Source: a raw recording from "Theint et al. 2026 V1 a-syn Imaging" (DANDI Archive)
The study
Thy1-jRGECO1a mice received injections into primary visual cortex (V1) of either alpha-synuclein pre-formed fibrils, which seed aggregates like those of Lewy body dementias, or a control solution. They were imaged awake through a cranial window over the following months to ask how cortical alpha-synuclein pathology affects spontaneous and visually evoked activity.

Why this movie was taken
It is one of many recordings, made 5 months after injection; which injection this mouse got is not stated. The mouse is awake and head-fixed; the field is upper-layer V1. Left: jRGECO1a fluorescence, which brightens in neurons and their processes when they fire and does not report aggregates. Right: same field as dF/F above each pixel's 30th percentile, black 0% to white +60%; faint flickering grain is photon noise. By protocol, gratings in one of 8 directions were shown to the opposite eye for 1 s, then 3 s of gray; onsets and directions are not in the file. The 59.6 s excerpt has 150 frames, 0.4 s apart, each averaging four raw frames (10 Hz), so brief events are blurred. Pixels 1.1 µm. Frames were rigidly aligned; depth motion and bleaching are uncorrected.

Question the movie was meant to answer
What activity, if any, do neurons and processes in this field show while gratings are presented, where and when?

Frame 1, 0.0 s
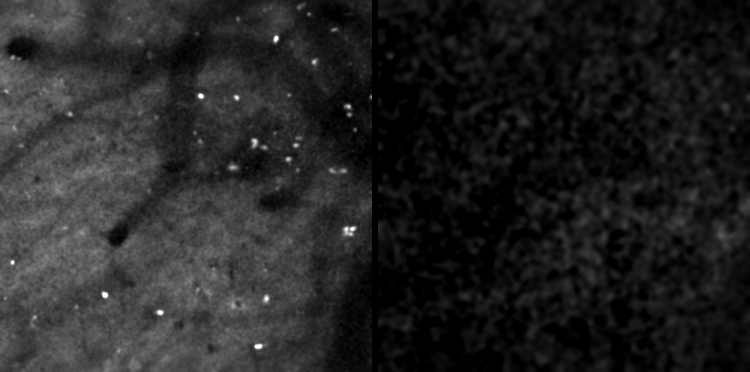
The field is upper-layer visual cortex, where pyramidal-cell dendrites and incoming axons form a dense neuropil fed by branching vessels. When a neuron fires, voltage-gated channels admit calcium, which binds jRGECO1a and brightens it. In anaesthetised Thy1-jRGECO1a mice the signal halves only about 0.11–0.18 s after the last response peak (PMC6181368), so a brief burst can come and go within one or two frames here. Gratings drive V1 through retina and thalamus, and individual neurons prefer particular orientations or directions, so each stimulus should recruit only some cells and processes. The experiment asks whether alpha-synuclein aggregates, which can disturb synapses and excitability, alter this activity; the injection here is unknown, and the indicator cannot show aggregates.

At present the tissue is close to rest. Neuropil supplies the diffuse baseline fluorescence, vessels cross it as unlabelled, light-absorbing branches, and few neuronal somata stand out, so this plane probably lies mostly among processes. The compact bright spots show almost no dF/F, so they are not reporting firing at this moment; they are probably indicator held in lysosomes, where it accumulates in these mouse lines (PMC6181368), or autofluorescent lipofuscin. The neuropil toward the lower right sits slightly above baseline, with a faint ring beside the spot cluster near the edge. That could be weak shared activity, slow bleaching or a depth shift; one frame cannot tell, nor link it to a grating.

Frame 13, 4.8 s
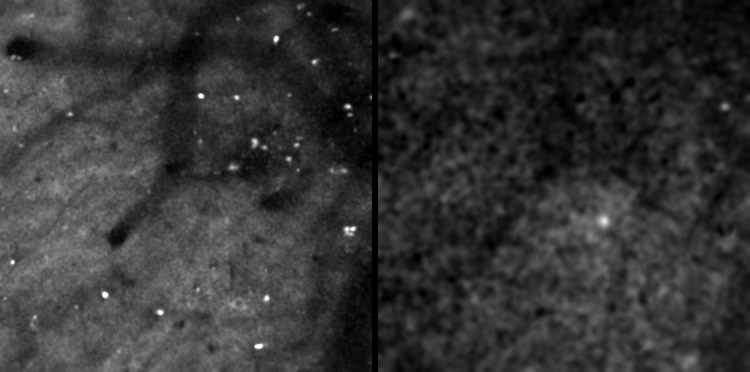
The neuropil is now joining in a shared rise in activity, strongest in the tissue below the vessel branch, where a small compact structure brightens well above its surroundings. At 3.2 s the same tissue was close to baseline, and only a faint patch in its lower part had risen by 4.0 s. The compact structure was already lit at 4.4 s, before the rise reached its peak. Many dendrites and axons have probably taken in calcium together, while the compact signal is probably one strongly active dendrite cut in cross-section, or the edge of a cell body.

Earlier, a curved process beside a ring-like probable soma in the lower field gave a clearer sign of firing. It lit at 1.6 s, peaked at 2.0 s about 45% above its median fluorescence, and was nearly back by 2.8 s. The soma itself had brightened briefly at 1.2 s. A signal with the shape of a process, confined to it and lasting about a second, is best read as a dendrite or the rim of a second soma taking in calcium. Individual elements are therefore active at different moments, as expected of sparse cortical firing.

A grating or an arousal change could drive the broad rise. The static bright spots do not rise with the tissue around them, which fits fluorescence that does not follow calcium. The tissue shadowed by the large vessel also brightens by almost 10%, so a small depth shift or stray light may contribute.

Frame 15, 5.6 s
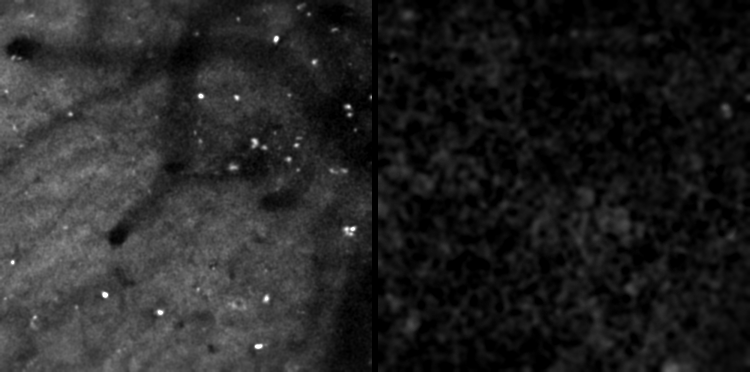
The shared rise has ended, and the neuropil is back near baseline across the field. At 5.2 s the wider tissue was already dimmer, while the patch below the vessel branch still held much of its signal. By 5.6 s only a faint, broader glow remains where the compact structure had been brightest. That structure had lost only about a quarter of its signal by 5.2 s and faded by 5.6 s, about 1.2 s after it first lit. jRGECO1a in these mice is fast enough to lose most of a single burst within 0.4 s, so firing or calcium entry probably continued past the peak before pumps and exchangers cleared it.

The compact signal and its surrounding patch are the best candidates for real activity in this episode. The lower neuropil rose by about 13%, more than the roughly 10% seen in tissue shadowed by the large vessel. A static spot near the field edge also brightened by about a third at 5.2 s, so a small depth shift probably added to the field-wide part. A weak signal also remains at the lower edge of the field. One rise cannot show whether a grating or arousal drove it.

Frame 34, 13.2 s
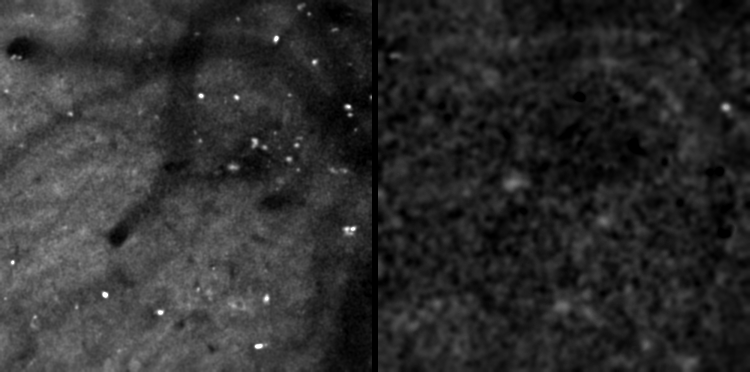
Activity in this field stays sparse and brief, with different small elements brightening at different moments. At 6.8 s the neuropil in the lower part of the field rose modestly, together with the ring-like probable soma, whose nucleus probably excludes the indicator, and the curved process beside it. The soma was still lit at 7.2 s, and the rise was gone by 8.0 s. The process brightened again at 9.6–10.0 s. Another compact element, between the oblique vessel's end and the soma, flashed at 11.6 s, dimmed, and flashed again at 12.8 s; it is still lit at 13.2 s. Two more elements now stand out with it, one beside the oblique vessel and one below the vessel branch, where the 4.8 s signal lay. All are probably active dendrites or the edges of somata.

Between these events nearly the whole field sank to or below baseline, at 8.0 s and again at 11.2–12.4 s. The static spots kept their brightness, so this was not a loss of detected light. Neuropil in mouse V1 fluctuates coherently over at least 200 µm (PMC5519560), so shared quiet is possible, and a depth shift could add to it. The 4 s spacing equals the trial length, but two dips cannot establish stimulus locking. At 13.2 s the tissue shadowed by the large vessel brightens about twice as much as open neuropil, so another brain shift may explain some of the signals.

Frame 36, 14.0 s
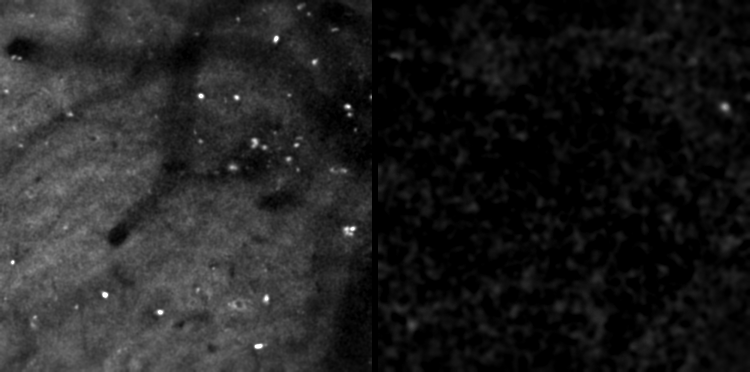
The field has fallen back towards rest, and no neuron or process shows a convincing calcium transient at 14.0 s. The three compact signals had faded into or close to the background by 13.6 s, while the surrounding neuropil dropped over the same step. jRGECO1a in these mice loses most of a brief transient within 0.4 s, so such a fast loss does not argue against firing. The joint loss with the neuropil fits one shared episode ending, or the brain returning to its earlier depth.

There is some support for the second reading, because the ring-like probable soma regains its dark centre by 14.0 s. The element that flashed at both 11.6 and 12.8 s remains the better candidate for firing, since it lit twice, the first time while most of the field was quiet. The one remaining compact signal coincides with a static bright spot near the field edge and fades only slowly, so displacement explains it better than firing. The tissue is not as dark now as at 8.0 or 11.2–12.4 s, so this pause neither adds to the 4 s spacing of those lows nor breaks it.

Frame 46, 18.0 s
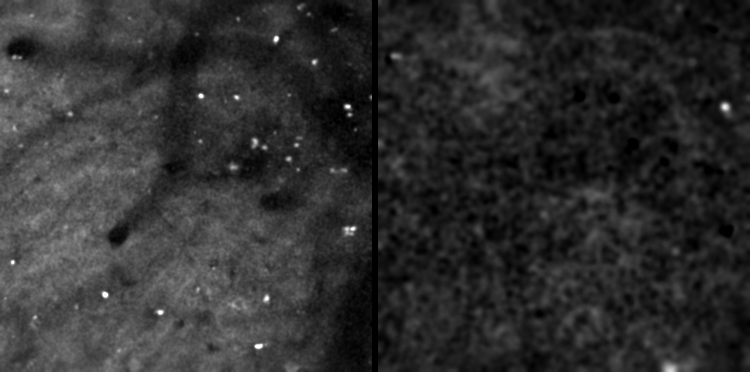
The cortex stayed mostly quiet, and then the neuropil signal rose modestly across the field by 18.0 s, with one compact structure at the lower edge of the field brightening strongly. The tissue between the oblique vessel's end and the ring-like probable soma rose faintly at 16.0–16.4 s, but nearly the whole field was below baseline by 16.8 s. The static spots did not dim to match, so detected light was not lost; shared quiet in the neuropil or a depth shift could both produce this.

Brain movement probably explains much of the later rise. By 17.2 s the tissue shadowed by the large vessel brightens ahead of the open neuropil, and at 18.0 s it is up about 14% against about 6%. A static spot near the field edge rises by about 60%, and the soma's dark centre blurs. The patch below the vessel branch brightens too, but without the compact signal seen there at 4.8 s, so it resembles that episode only in part.

The edge structure is a better candidate for firing, as is the curved process beside the soma, which brightens at 17.6 s. The edge structure was not evident at 17.2 s and now stands about 30% above its average raw fluorescence. It is probably a firing soma or thick dendrite, although a cell shifting into focus could look the same. Neither change can be tied to a grating.

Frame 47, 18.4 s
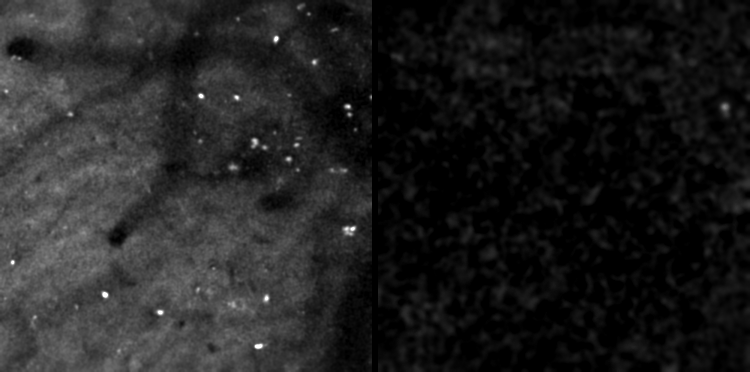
The neuropil has dropped back towards baseline across nearly the whole field within a single 0.4 s step, and no cell or process is clearly firing at 18.4 s. The patch below the vessel branch, the curved vessel and the tissue around the ring-like probable soma all lost their signal together. A partial return of the brain towards its earlier depth is involved: the static spot near the field edge falls from about 60% to about 30% above its usual brightness, while the soma's dark centre is still blurred. Neuropil activity that is shared across the field could end together as well.

The edge structure has almost vanished over the same step. jRGECO1a in these mice loses most of a brief transient within 0.4 s, so losing the signal this fast fits a short burst of firing. A cell moving briefly into focus would also fit, and a single bright frame cannot separate the two. Nothing here can be assigned to a grating.

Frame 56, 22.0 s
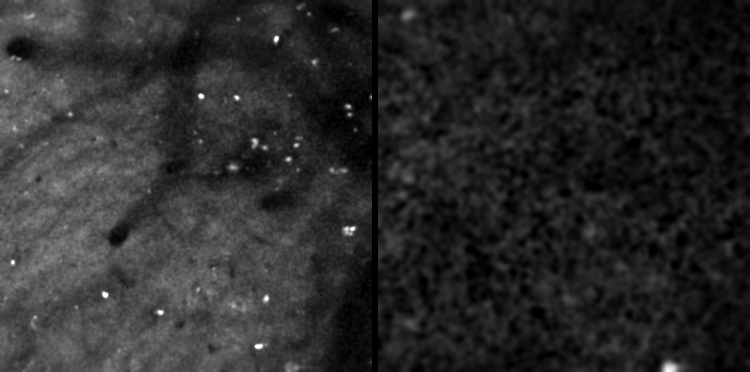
One compact element at the lower edge of the field is now the clearest candidate for a firing neuron. It was absent at 20.8 s, appeared at 21.2 s, was bright by 21.6 s and peaks at 22.0 s, about 40% above its average raw fluorescence. That fits a soma or thick dendrite taking in calcium during sustained or repeated firing. The shadowed tissue under the vessels and the static spot near the field edge are at about their usual levels this time, so brain movement is an unlikely cause, although a small depth shift remains possible. It lies where the structure flashed at 18.0 s, which gives firing more weight there too, and the two peaks are 4.0 s apart, the trial length.

Earlier, the lower neuropil rose at 19.6 s, most strongly between the end of the oblique vessel and the ring-like probable soma, where small elements stood out, while most of the upper field stayed dark. This regional pattern could reflect shared input to local processes; its almost complete loss by 20.0 s fits the fast indicator, but leaves a focus change possible. The faint lift at 22.0 s covers the whole field and could be shared neuropil activity or a small shift, and nothing here can be assigned to a grating.

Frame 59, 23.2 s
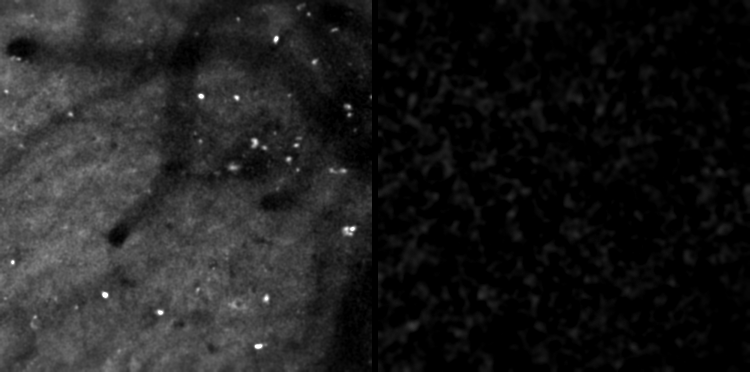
Activity briefly spread among neighbouring elements in the lower field, and by 23.2 s the cortex there was quiet again. The edge structure dimmed at 22.4 s, was weak at 22.8 s and gone by 23.2 s. This decline is slower than jRGECO1a alone would give after a single burst, so the cell probably went on firing at a falling rate, unlike the one-frame event at 18.0 s.

As it faded, two other elements near the lower edge brightened at 22.4 s. One, below the ring-like probable soma, is itself a small open ring in the raw fluorescence, so it is probably a second soma seen in section. A faint line ran from it towards the curved process beside the first soma, as a dendrite would. The other element lies farther from the edge structure and left a clear trace at 22.8 s. These cells or processes were probably active together, although tissue moving through focus could still explain part of the sequence.

The wider neuropil rose at 22.8 s, then fell to or below baseline in one step. Shared neuropil activity can end this fast with this indicator, and so can a depth shift. No grating response can be identified.

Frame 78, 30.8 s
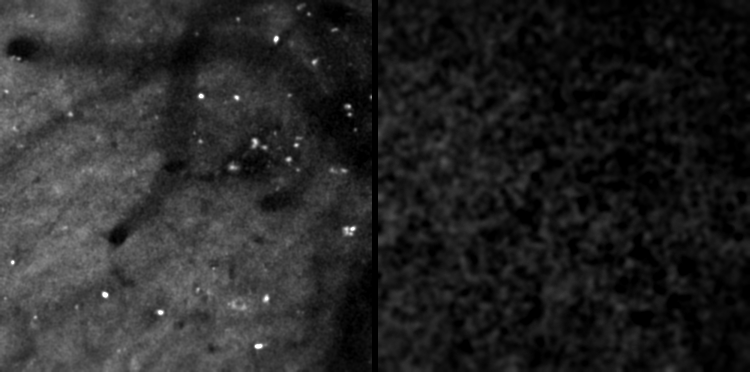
The edge structure now looks like a repeatedly active neuron. It builds from 25.2 s to a peak at 25.6 s and from 29.6 s to a peak at 30.0 s, in the same place, and is absent or faint at 24.4, 27.2 and 28.4 s. With the 18.0 and 22.0 s events this makes four peaks 3.6–4.4 s apart, close to the trial length. Vessel shadows and the static spot near the field edge change little at the last three peaks, so movement alone is unlikely. Grating-driven input could produce that rhythm, probably in a broadly tuned cell if directions changed between trials. Without onset times, chance or another rhythm in the animal remains possible.

The strongest event elsewhere came at 28.8 s. The curved process beside the ring-like probable soma, which had lit modestly at 25.6 s, rose by about 30%, and so did a compact element between it and the oblique vessel's end, with fainter ones alongside. The ring itself did not brighten, so the process probably belongs to another cell. Most of this was lost by 29.2 s, as expected of a brief burst.

The neuropil was regional at times: upper tissue rose at 24.4–24.8 s and lower tissue at 27.6–28.8 s, which could be shared local input or a focus shift. At 30.8 s the whole field lifts faintly, which shared neuropil activity or a small shift would both explain.

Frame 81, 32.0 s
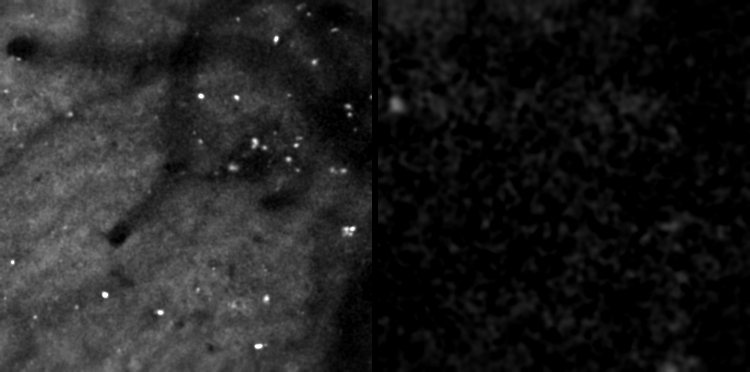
A small element in the neuropil near the round vessel profile is probably starting to fire. It was not evident at 31.2 s, appeared faintly at 31.6 s and is clearly brighter at 32.0 s, about a quarter above its median fluorescence. It began to rise while most of the field was at or below baseline, so a shared change in detected light cannot explain it. The element is probably a dendrite or the edge of a soma accumulating calcium, although a cell drifting into focus remains possible.

A weak signal also appears at the lower edge at 31.6–32.0 s, where the edge structure lies. It is only about a third of that structure's earlier peaks, so it may be a few spikes and does not count as another full event.

The neuropil's faint lift at 30.8 s was gone by 31.2 s, a loss that a fast indicator allows and that cannot by itself separate neural quiet from a depth shift. Only a weak, patchy rise is present by 32.0 s.

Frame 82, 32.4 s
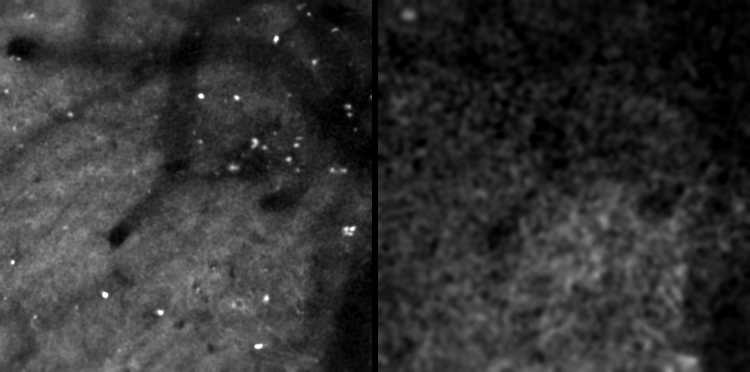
The lower neuropil is now showing one of the stronger candidates for shared neural activity. Between 32.0 and 32.4 s it rises from near baseline across a broad patch below the vessel branch, while the upper tissue lifts only weakly. It is about 13% above its mean, whereas tissue shadowed by the large vessel is barely 1% above, and the oblique vessel's end and the neighbouring dark vessel profile remain unlit. A simple brightening of all detected light or a repeat of the 18.0 s shift does not explain this pattern. Many dendrites and axons are probably taking in calcium together, and faint linear signals near the lower edge fit individual processes.

A neighbour of the edge structure, just beside it and not lit in its earlier events, brightens most strongly with them, to about a third above its average raw fluorescence. The edge structure itself is up too, but less. The neighbour is probably another soma or dendrite recruited by the shared input.

The element near the round vessel has lost about half its signal, a decline that fits a brief transient ending. Whether a grating or arousal drove the patch is unknown.

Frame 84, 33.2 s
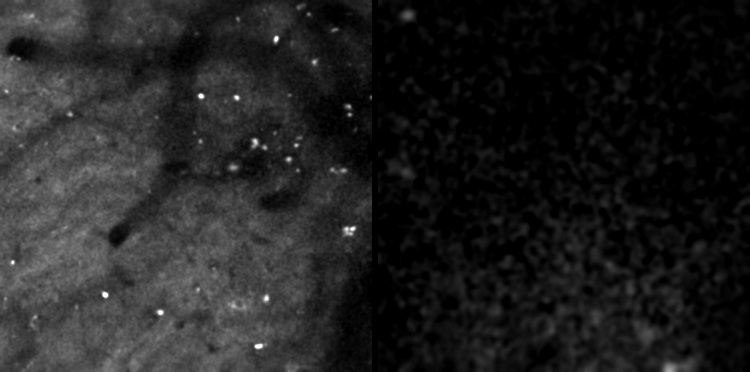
The lower neuropil's shared rise is ending in steps, slower than jRGECO1a itself decays in these mice, so activity there probably wound down over most of a second. At 32.8 s the upper tissue had already reached baseline while the patch below the vessel branch kept part of its signal, and by 33.2 s only a faint residue remains in the lowest tissue. This graded, regional loss supports the neural reading.

The active elements at the lower edge change over as it ends. The neighbour of the edge structure is still bright at 32.8 s and much dimmer at 33.2 s, when the edge structure itself stands out, about 20% above its average raw fluorescence. Two adjacent cells or dendrites are therefore active here, one with the shared rise and one just after it. The edge structure's signal comes 3.2 s after its 30.0 s peak, somewhat short of the earlier spacing of about 4 s. A small spot between the ring-like probable soma and the lower edge appears chiefly at 32.8 s; that is long enough for a short burst with this indicator, but too brief to be sure. No grating response can be identified.

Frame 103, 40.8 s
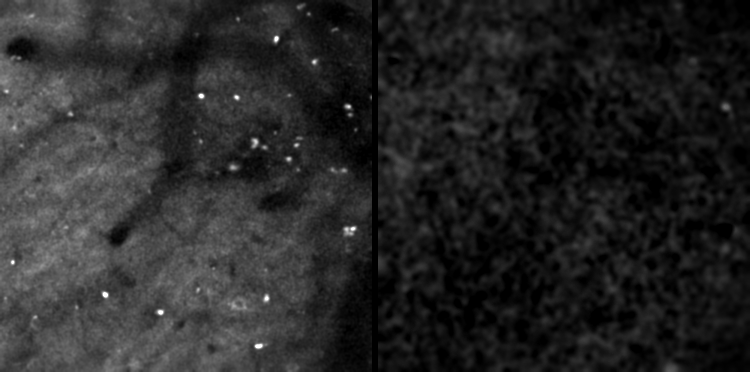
A curved process beside the ring-like probable soma is the clearest firing element of this stretch, within lower neuropil that is probably driven in recurrent, short-lived episodes. The process is faintly lit at 36.8 s, peaks at 37.2 s about 35% above its median fluorescence, keeps a tail at 37.6 s and is gone by 38.0 s. It lit in the same shape at 2.0 and 28.8 s, and the ring does not brighten with it, so it is probably a dendrite, or the rim of a soma, of another cell.

Around it, the lower neuropil rises weakly at 35.6 s while most of the upper tissue stays dark. By 36.8 s the whole field has lifted, with a compact element between the oblique vessel's end and the ring standing out; this region also rose at 19.6 and 28.8 s, which strengthens the reading of shared local input. As it fades, tissue far to the other side of the oblique vessel stays raised at 37.2–37.6 s. At 39.6 s the lower tissue rises again, with a faint streak beside the ring that is probably a dendrite. Together with 28.8 and 32.4 s, these rises come roughly 3–4 s apart, near the trial length, but without onset times this does not establish grating drive.

After another field-wide low at 40.0 s, the neuropil shows only a weak lift at 40.8 s, and the edge structure is faintly lit.

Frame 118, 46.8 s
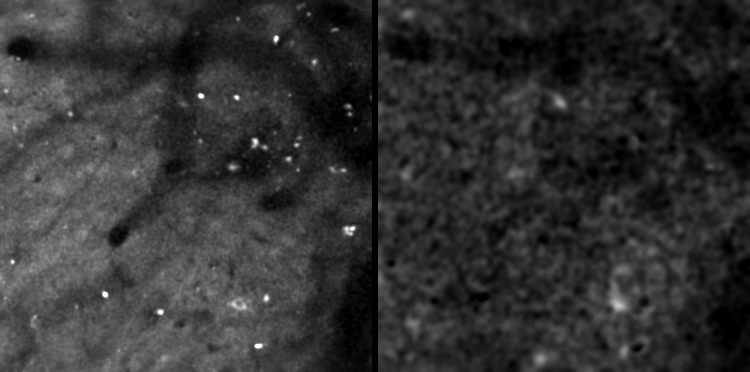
The ring-like probable soma is now the strongest signal in the field and is probably firing. A faint signal lay beside it at 45.6 s, its rim was bright at 46.0 s, and at 46.8 s it is brighter still, with calcium-driven signal concentrated along one side of its cytoplasm. It brightened more weakly at 1.2 and 6.8–7.2 s, so this is its strongest episode so far. Some movement is mixed in: fine structure has matched the usual plane less well since about 43.6 s, the dark centre is partly filled, and the neuropil lifts more than the tissue shadowed by the large vessel. The spot beside the vertical vessel branch, lit since 46.0 s, is harder to judge.

Earlier, the edge structure was active again. It peaked at 41.2 s, about 20% above its average raw fluorescence, and was gone by 42.4 s. That is 8.0 s after its last event, two trial lengths, with none between. The lower neuropil rose by 42.8 s within a field-wide lift, and nearly everything fell to or below baseline by 43.2 s; shared neuropil quiet or a depth shift could do this, since the static spots did not dim. One small element near the lower edge, separate from the edge structure, stayed faintly lit through that fall, which fits local calcium in a dendrite or partly sectioned soma. No grating response can be identified.

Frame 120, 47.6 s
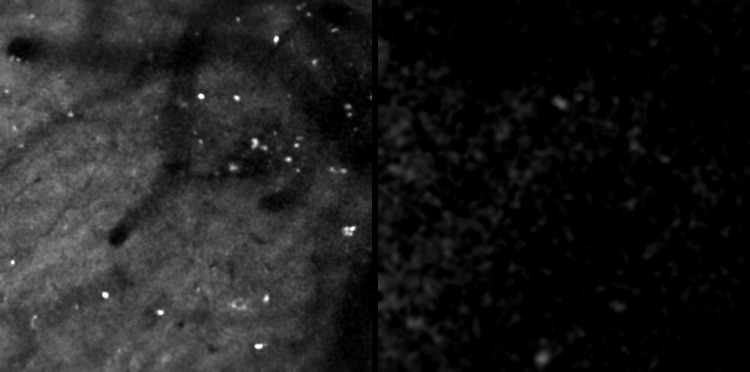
The field-wide lift has ended, leaving small elements as the candidates for residual calcium. By 47.6 s most neuropil is at or below baseline, with a weak signal left mainly in the tissue left of the oblique vessel. Neuropil activity shared across the field, or a depth shift, could end this way; the static spots have not dimmed, so light was not lost.

The ring-like probable soma faded more gradually, from a bright arc at 46.8 s to one spot at 47.2 s and then a trace. That fits a cell firing at a falling rate, since jRGECO1a here decays faster than this, although its outline also changed and focus may contribute.

A compact element at the lower edge falls in steps too, from about 27% at 46.8 s to 15% at 47.6 s, probably a dendrite or partly sectioned soma with calcium still raised. The spot beside the vertical vessel branch declines the same way, outlasting the neuropil, so it may be a small active process as well. Neither can be tied to a grating.

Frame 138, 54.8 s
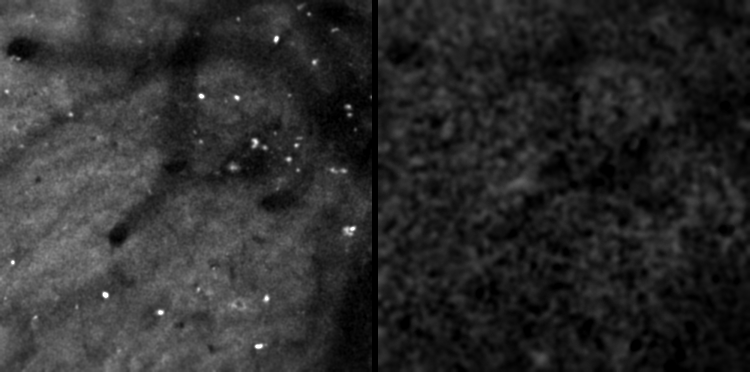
Most of the field stays quiet, but a few single elements fire. The clearest lies below the ring-like probable soma: at 53.2 s a small open ring brightens by about 25%, leaves a tail at 53.6 s and lights again at 54.4 s. It is the site that lit at 22.4 s, and its ring shape in the raw fluorescence fits a second soma with an unlabelled nucleus. Earlier, at 49.2 s, while nearly all the field was still dark, one element at the lower edge and one beside the oblique vessel lit up and faded by about 50.4 s; the first is not the lower-edge element that was bright at 46.8 s. Part of this may be movement, because the shadowed tissue and the static spot near the field edge rose at the same time.

The whole field, vessels included, reaches its lowest level of the recording so far at 48.4 s, about 10% below average in open neuropil. The static spots keep their brightness, so this is not a loss of light; a shared pause in neuropil activity or a depth change could produce it. The upper tissue then lifts modestly at 50.0 s and dims by 51.2 s. A weak patch below the dark vessel profile stands out at 52.4–52.8 s, possibly faint shared input to local processes.

At 54.8 s the neuropil lifts almost everywhere, with a faint streak beside the oblique vessel that could be a dendrite. No grating response can be identified.

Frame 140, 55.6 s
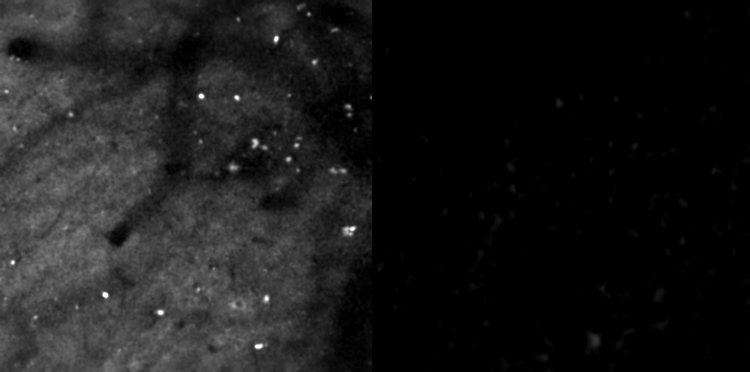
The neuropil is returning to rest, and one small element near the lower edge may be taking in calcium on its own. Most of the lift is gone by 55.2 s, and by 55.6 s nearly the whole field is at or below baseline. This two-step fall is slower than jRGECO1a decay in these mice, so activity may have wound down. Tissue shadowed by the large vessel falls by a larger fraction than open neuropil, so a change in depth or stray light may contribute. The vessels themselves stay sharply outlined, and the static spots keep their brightness.

The streak beside the oblique vessel becomes a faint, broader patch at 55.2 s and is gone by 55.6 s. That fits a brief local signal fading, though tissue displaced along the vessel would look similar.

Two weak lower-edge elements also fade after 55.2 s, leaving at most a trace. The new element, between them and the ring-like probable soma, appears only at 55.6 s, against the general fall, and is weak. It may be a dendrite or partly sectioned soma, but one frame cannot separate firing from a focus shift or show a grating response.

